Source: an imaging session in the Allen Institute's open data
# When the mouse stops: a thin sheet of inhibitory cells in visual cortex builds up during rest

For 21 minutes this mouse ran almost without a break, never holding still for much more than two seconds. Then it rested. Most of the inhibitory neurons in its primary visual cortex quietened within a second or two. But 23 of the 493 recorded cells, all near the cortical surface, waited about three seconds and began to climb. They did so in rest after rest, together, across 400 µm of cortex.

The majority had a history too. Later in the hour, running at the same speed past the same pictures came with markedly more inhibitory activity, especially just after a rest. The inhibitory cells in this patch of cortex thus depended on what the animal had been doing over the past seconds, and perhaps minutes, while the pictures could be read from their activity throughout.

## The circuit and the experiment

Cortical inhibitory neurons fall into a few families, known from other work. Parvalbumin cells restrain the cell bodies of excitatory neurons, and somatostatin cells restrain their dendrites. VIP cells mainly inhibit other inhibitory cells. Neurogliaform cells and their relatives, common in layer 1, release GABA diffusely among the dendritic tufts where feedback from other areas arrives.

In this four-month-old male mouse, inhibitory neurons of every family were targeted with the calcium indicator jGCaMP8s. The families cannot be told apart here, so any identity offered below is a guess. Eight stacked planes, from 40 to 312 µm deep and so spanning roughly layers 1 to 3, were each imaged about 11 times a second for an hour. Activity is given as ΔF/F, the fractional rise in a cell's fluorescence above its baseline. No pupil, eye or face measurements were available, so a rest means only a still wheel.

The mouse was at the training stage that introduces natural photographs. One of eight pictures flashed for 250 ms every 750 ms, with grey between, and repeated until it was swapped for another. A prompt lick after the swap was a hit and earned water. Sixteen swaps came with free water and count as neither hits nor misses. The mouse was head-fixed on a wheel and free to run.

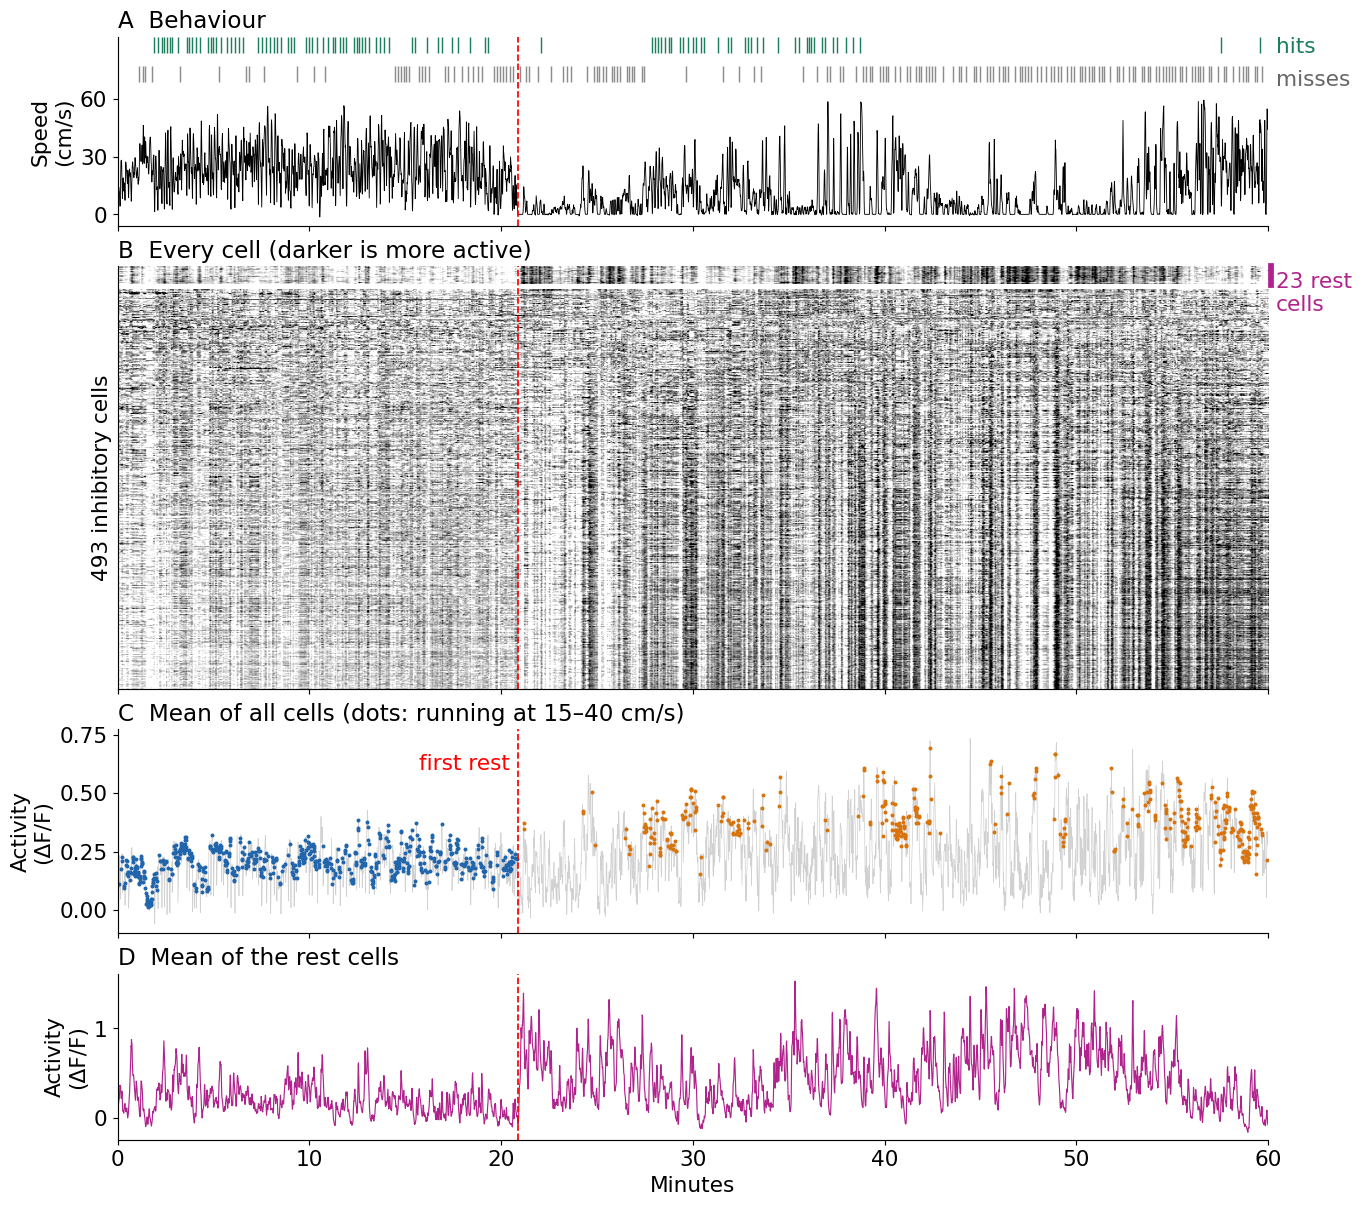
The mouse understood the task but worked in shifts (panel A). It caught 54 of 66 changes in the first 14 minutes, lapsed, caught 36 of 48 between minutes 28 and 39, and then caught only 2 of the last 100. It licked on just 3 of 42 sham changes. Working and running came apart: the mouse was already missing changes before its first rest, and it ran hard in the last minutes while hardly answering at all. After the first rest, at the dashed line, running came in bouts and nearly the whole population swung more widely (panels B to D).

## 1. A small group of cells climbs with time spent still

Movement raised activity in most cells, as is well known for inhibitory neurons during visual stimulation (Pakan and colleagues, eLife, 2016). Once the mouse had begun to take rests, 82% of cells were reliably more active during running than during stillness, and 8% were less active. About half of that minority belonged to one tightly correlated group of 23, called rest cells below.

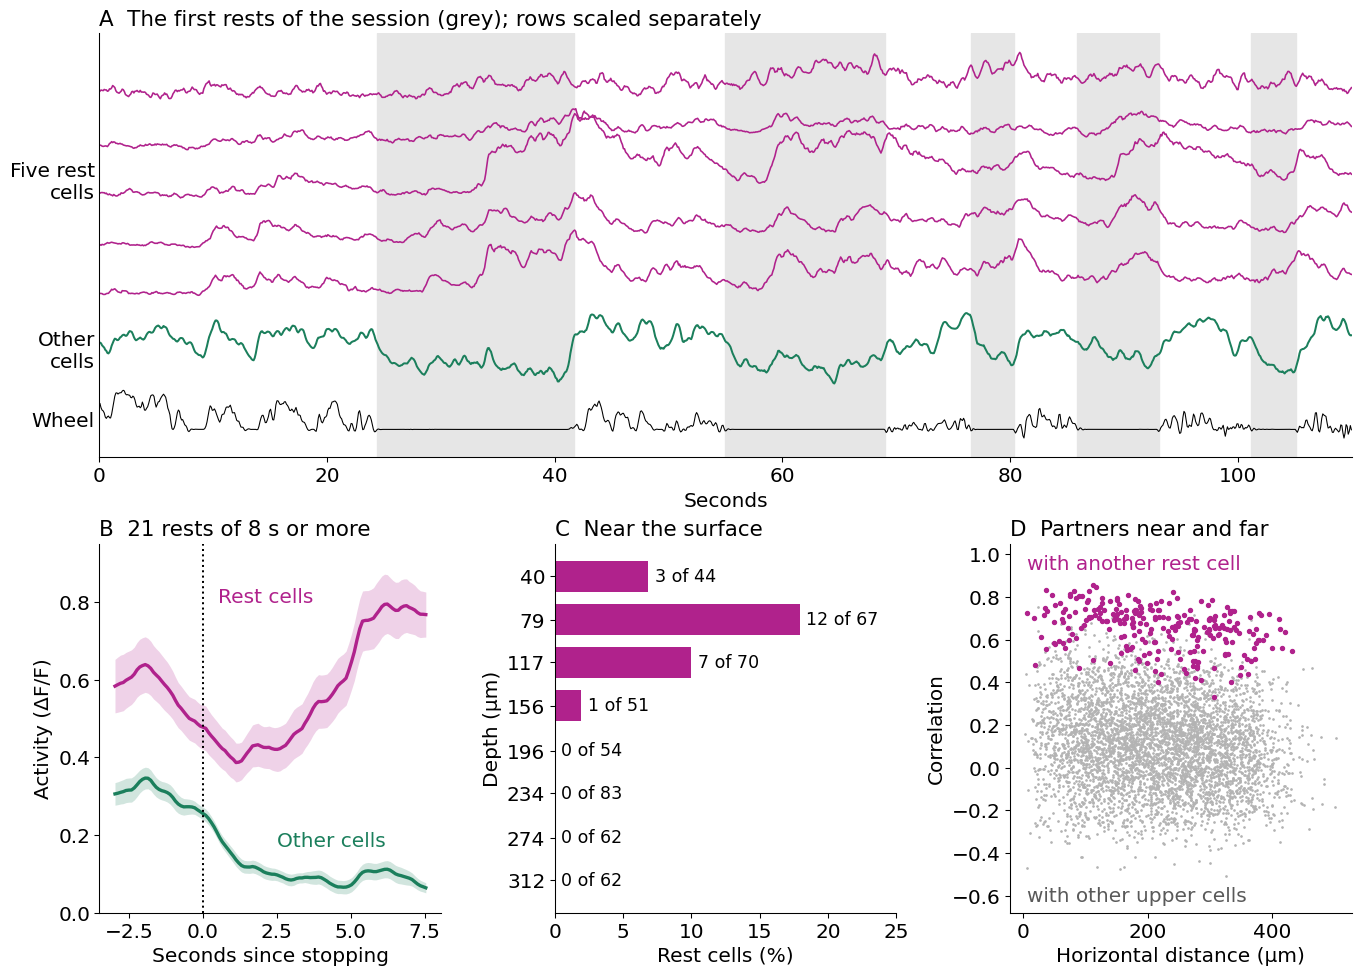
When the wheel stopped, the rest cells first dipped along with everything else, from a level of about 0.6. They turned upward after about three seconds and had overshot that level by six (panels A and B). Across 37 rests lasting at least six seconds, their mean activity went from 0.45 near the start to 0.86 near the end. It rose in 33 of the 37, by far more than at randomly chosen times. The other cells meanwhile slipped from 0.12 to 0.10. All 23 rest cells rose reliably. So did 62 other cells, spread over all depths, but typically by only a quarter as much, so the group is the extreme of a wider tendency.

The wheel was motionless and the mouse did not lick during these rests. Nor did the rise leak in from surrounding tissue: the cell bodies brightened by 20% and their surroundings by 3%.

A climb that ends when the animal moves could be preparation to move, but there is little sign of that. At a given time into a rest, the group's activity did not reliably predict an imminent restart (a score of 0.55, where 0.5 is guessing and the uncertainty runs from 0.46 to 0.64). Neither are the cells simple stillness detectors. They stayed high as movement resumed and took seconds to subside, and they had smaller surges during running. Their mean was 0.71 in stillness, 0.34 in the later, intermittent running and 0.22 in the long opening run.

The delay suggests that something must wear off before these cells become active. Cholinergic axons in visual cortex signal whether a mouse is moving (Yogesh and Keller, eLife, 2024), and cholinergic and noradrenergic activity follow pupil-linked arousal (Reimer and colleagues, Nature Communications, 2016). My guess is that the rest cells are held down by such a signal, directly or through other interneurons, and escape as it fades.

## 2. The rest cells form a thin, wide sheet that acts as one

Nineteen of the 23 lay in the planes at 79 and 117 µm, around the border of layers 1 and 2 (panel C). At 79 µm they made up 18% of the inhibitory cells. No clear member was found among the 261 cells at 196 µm or deeper.

Sideways, they were scattered over the whole field. Two rest cells had an average correlation of 0.65, and distance mattered little: 0.69 within 100 µm and 0.62 beyond 300 µm (panel D). A rest cell correlated at only 0.14 with the non-members lying within 50 µm of it, and at 0.09 with non-members overall. With the effects of picture, recent movement and overall population activity taken out, members still correlated at 0.45.

The group was visible before the mouse ever rested. Fluctuations during the first 21 minutes alone marked out several clusters, and one of them held 22 cells, 18 of them members. That cluster went on to climb from 0.44 to 0.82 in the later rests, while no other sizeable cluster rose by even 0.1. This points to a standing feature of the circuit, perhaps a cell type whose members share an input or are electrically coupled.

Other work offers candidates. Bugeon and colleagues (Nature, 2022) identified interneurons in this area by their gene expression. Most VIP cells preferred running, but a putative layer 1 VIP type expressing reelin preferred quiet, synchronized states, as did one neurogliaform subtype. Either would suit the depth seen here. Long-range somatostatin cells expressing Chodl also grow more active with time spent still (Nature, 2026), but they make up under 1% of inhibitory neurons, against 5% for this group. Whatever their identity, the rest cells are placed to change inhibition near the dendritic tufts several seconds into each rest.

## 3. The same running came with more inhibitory activity later in the hour

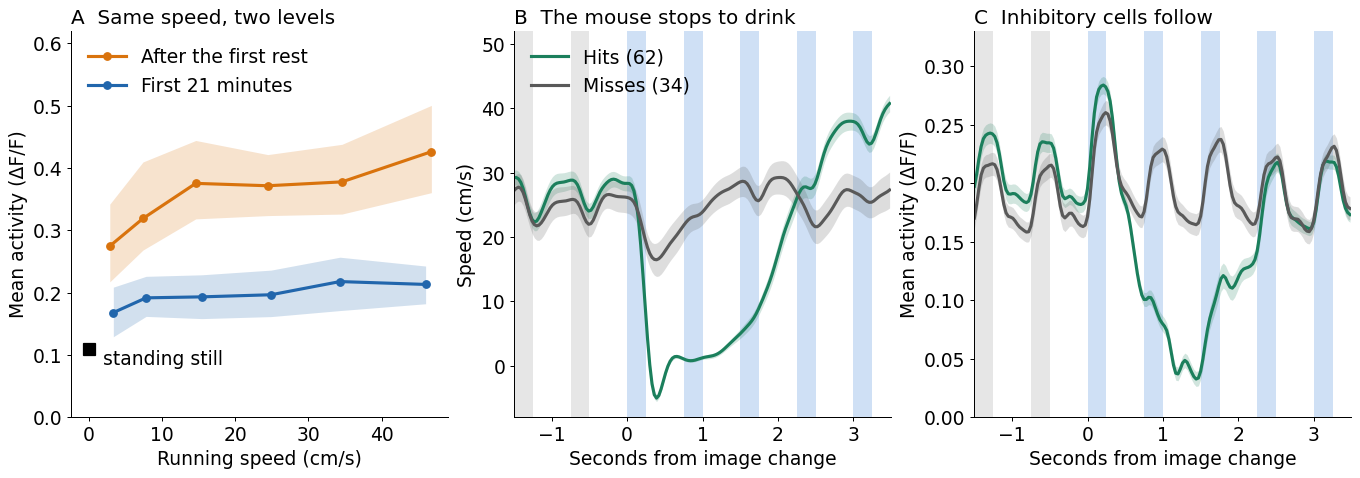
At matched speeds and with matched pictures, mean activity during running was 0.20 in the first 21 minutes and 0.38 afterwards (panel A, which shows medians and the middle half of values). The level was higher in 93% of cells and at every depth, and the cells' fluorescence, before any baseline was estimated, was 19% higher. The extra activity was a pedestal: the swing produced by each flash stayed at about 0.06. Speed itself mattered little in the opening run, where going from under 10 to over 40 cm/s moved the mean only from 0.17 to 0.20. Later it mattered more, moving it from 0.29 to 0.43.

Running activity went from 0.21 in the six minutes before the first rest to 0.34 in the twelve after it. That looks like a switch, but two gradual influences together account for the hour at least as well. One is recent movement. Running within 15 seconds of a rest gave 0.43, against about 0.35 later on. The level reached 0.49 between minutes 45 and 51, when the mouse seldom ran, and fell back to 0.34 in the last three minutes of nearly continuous running. Effort at the task made little difference: the level was 0.37 during the second working shift and 0.41 in the idle period that followed.

The other influence is a slow creep. The cells brightened by 0.3 to 0.4% a minute both within the opening run and across the later rests, where activity rose from 0.08 to 0.14. That is enough to explain about half of the 19%. The focus moved by no more than about 2 µm, but the creep could still reflect a change in the indicator or the tissue rather than in firing.

One possible mechanism for the first influence is that the arousal-related drive to these cells adapts during prolonged running and recovers with rest. It cannot be the whole story, since hard running at the end never brought activity back to the early level. A lasting change of internal state, such as satiety or restlessness, may contribute as well. A single hour in one mouse cannot separate that from the creep.

## 4. Rewards won on the run open a brief gap in inhibitory activity, mostly because the mouse stops

On a hit, a running mouse braked hard. Its speed halved about 0.22 s after the change, well before the typical first lick at 0.55 s. Inhibitory activity jumped briefly for the new picture and then collapsed, reaching bottom at about 1.5 s and recovering as running resumed. Panels B and C show this for the opening run, with flashes of the new picture in blue. There the mean fell from 0.21 to 0.07 between 0.75 and 1.5 s after the change on hits, touching 0.03 at its lowest, and did not fall on misses. Across all 103 hits, 83% of cells fell reliably and only 3% rose.

This looks like a reward signal, but most of it belongs to stopping. Activity dropped by 0.14 in 77 rewarded stops and by 0.12 in 45 stops with no licking or water, which mostly came later and began from a higher level. Allowing for starting level and time in the session, rewarded stops were about 0.04 deeper, which could reflect drinking or simply sharper braking. On 15 hits made when the mouse was already nearly stationary, activity started low and did not drop at all. The cells most raised by running fell furthest (rank correlation 0.64). The stops to drink ended too soon to recruit the rest cells.

Reward activates most VIP cells across the cortex in mice learning an auditory task (Szadai and colleagues, eLife, 2022). Few cells rose here, but VIP cells are a minority of inhibitory neurons, and their response could be hidden by the withdrawal of movement-related drive. For a mouse that runs while it works, water arrives just as its inhibitory cells go quiet. Whether that favours learning is an open question, since excitation may fall too and was not measured.

## 5. The cells keep reporting pictures and changes after the mouse stops answering

Individual cells were weakly but reliably selective. Picture identity affected 96% of them, yet accounted for only 10% of the typical cell's variation from flash to flash. Together they were precise: the population identified the picture on 98% of held-out flashes, where chance is 12.5%, and 50 random cells managed 85%. Accuracy was lower, 76%, on the first flash after a change. Every such error named the old picture, probably because its calcium lingered.

The code survived changes of state. A readout fitted only to the opening run was right on 97% of flashes in later running, 96% in stillness and 97% in the final 21 minutes, when the mouse had all but quit. Scores so near the ceiling hide some loss: 50 cells managed 89% during running but 76% in stillness.

A changed picture evoked twice the response of a repeated one, 0.069 against 0.035, and 59% of cells showed a reliable enhancement. It was gone by the next flash. The extra response was 0.041 on running hits, 0.027 on running misses and 0.031 on stationary misses. The advantage for hits was not statistically reliable. The wheel also suggests that some missed changes were seen: a fast-running mouse halved its speed on 42% of misses, against 15% of ordinary repeats, though the difference was clear only before it quit.

The likely mechanism is that interneurons inherit both their selectivity and their adaptation from the excitatory cells they pool. A new picture recruits inputs that have not adapted, whether or not the animal intends to lick. The lapses in this session probably arose beyond this circuit.

## 6. Upper cells tend to peak earlier in each flash than lower cells

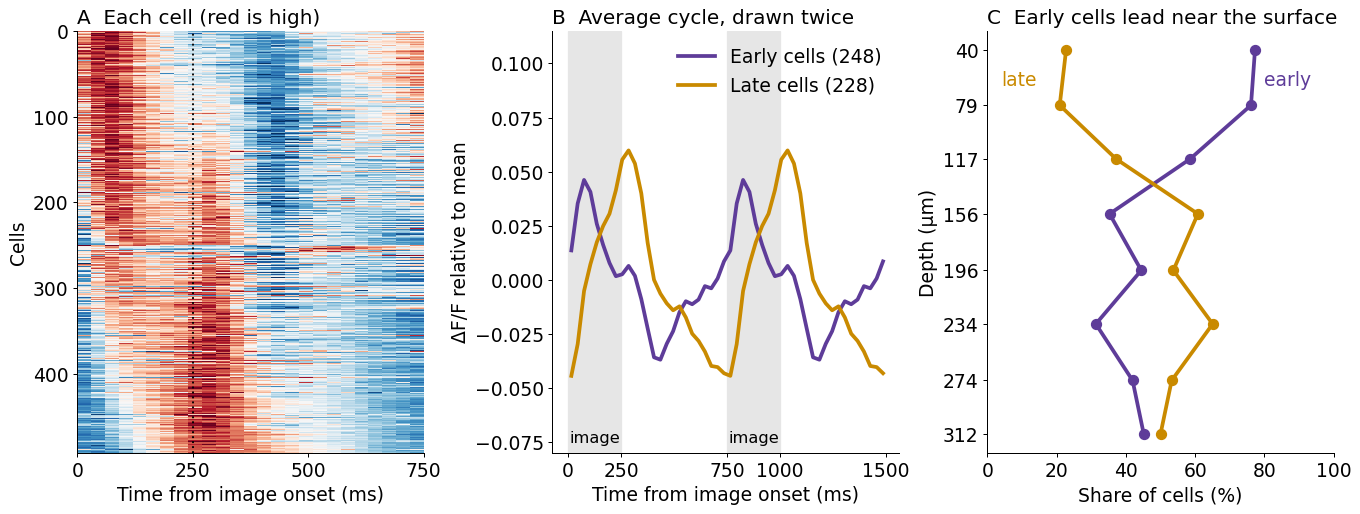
Nearly every cell, 97%, followed the flashes with a repeatable time course (panel A). Half peaked early, about 75 ms after picture onset, and 46% peaked late, at about 285 ms, just after the picture vanished; both times are uncertain by tens of milliseconds. Late cells also began rising at onset, and many cells had both bumps, so these are two ends of a range from brief to sustained responses. Early cells made up 77% of the two uppermost planes and 39% of those from 156 µm down (panel C). Late cells carried about twice as much picture-related variation, 14% against 7%.

Early cells reached their low point about 200 ms after the picture disappeared and then climbed through the grey interval (panel B). Such a climb was reliable in 46% of all cells. It was as large in stillness as in running, and it persisted after the mouse stopped working.

Timing was partly a matter of state. During stillness, 68% of cells peaked early, against 48% during running, and the difference between upper and lower planes shrank to 75% against 65%. Running may sustain the response of deeper cells through the flash, though the running mouse also slowed slightly with each flash, which could contribute.

VIP cells in well-trained mice ramp up between familiar pictures (Garrett and colleagues, eLife, 2020), and they may be among the climbing cells here. The climb need not mean expectation. Its size varied twofold with the picture just shown, which suits recovery from picture-driven inhibition, perhaps supplied by the late cells. No flashes were omitted at this training stage, so the two ideas could not be tested directly.

## 7. Depth separates cells somewhat more than sideways distance does

The rest cells are a sharp case of a milder general pattern. Within a plane, two cells' fluctuations around their usual picture responses correlated at 0.31 when they were under 50 µm apart, and still at 0.28 beyond 300 µm. For cells stacked nearly above one another, the correlation fell to 0.21 once they were more than 170 µm apart in depth. About half of that fall arose because cells in the top and bottom planes were weakly correlated even with their own neighbours.

Picture preferences formed no clear patches. Their similarity was about 0.2 for close and distant pairs alike, and even that may be signal shared with the surrounding tissue. A single population-wide fluctuation accounted for 31% of the variation not due to pictures. This is what one would expect if broad state signals reach the whole field, and the mix of cell types receiving them changes with depth.

A few cells were extreme. In the three most selective, at 117, 156 and 312 µm, picture identity explained 58 to 67% of the variation, about six times the typical share. Another cell, at 312 µm, held high plateaus lasting from about one and a half to four minutes, four times in the hour. It was only weakly related to running (correlation −0.25) or to the tissue around it (0.11). It may follow a slow state variable that the wheel does not reveal, or be capable of self-sustained firing.

## What this hour adds

Enhancement by running, adaptation to repeats and ramping between flashes were all expected. The particular findings are a superficial sheet of inhibitory cells that builds up seconds into a rest, and a majority whose activity at a given running speed is higher when the mouse has recently been still. Both come from one mouse, and both are observations of calcium in the inhibitory cells, not of the inhibition their targets receive. The rest cells offer the clearest prediction: if they are a cell type, they should share a molecular identity and reappear at the same depth in any mouse that stands still for six seconds.

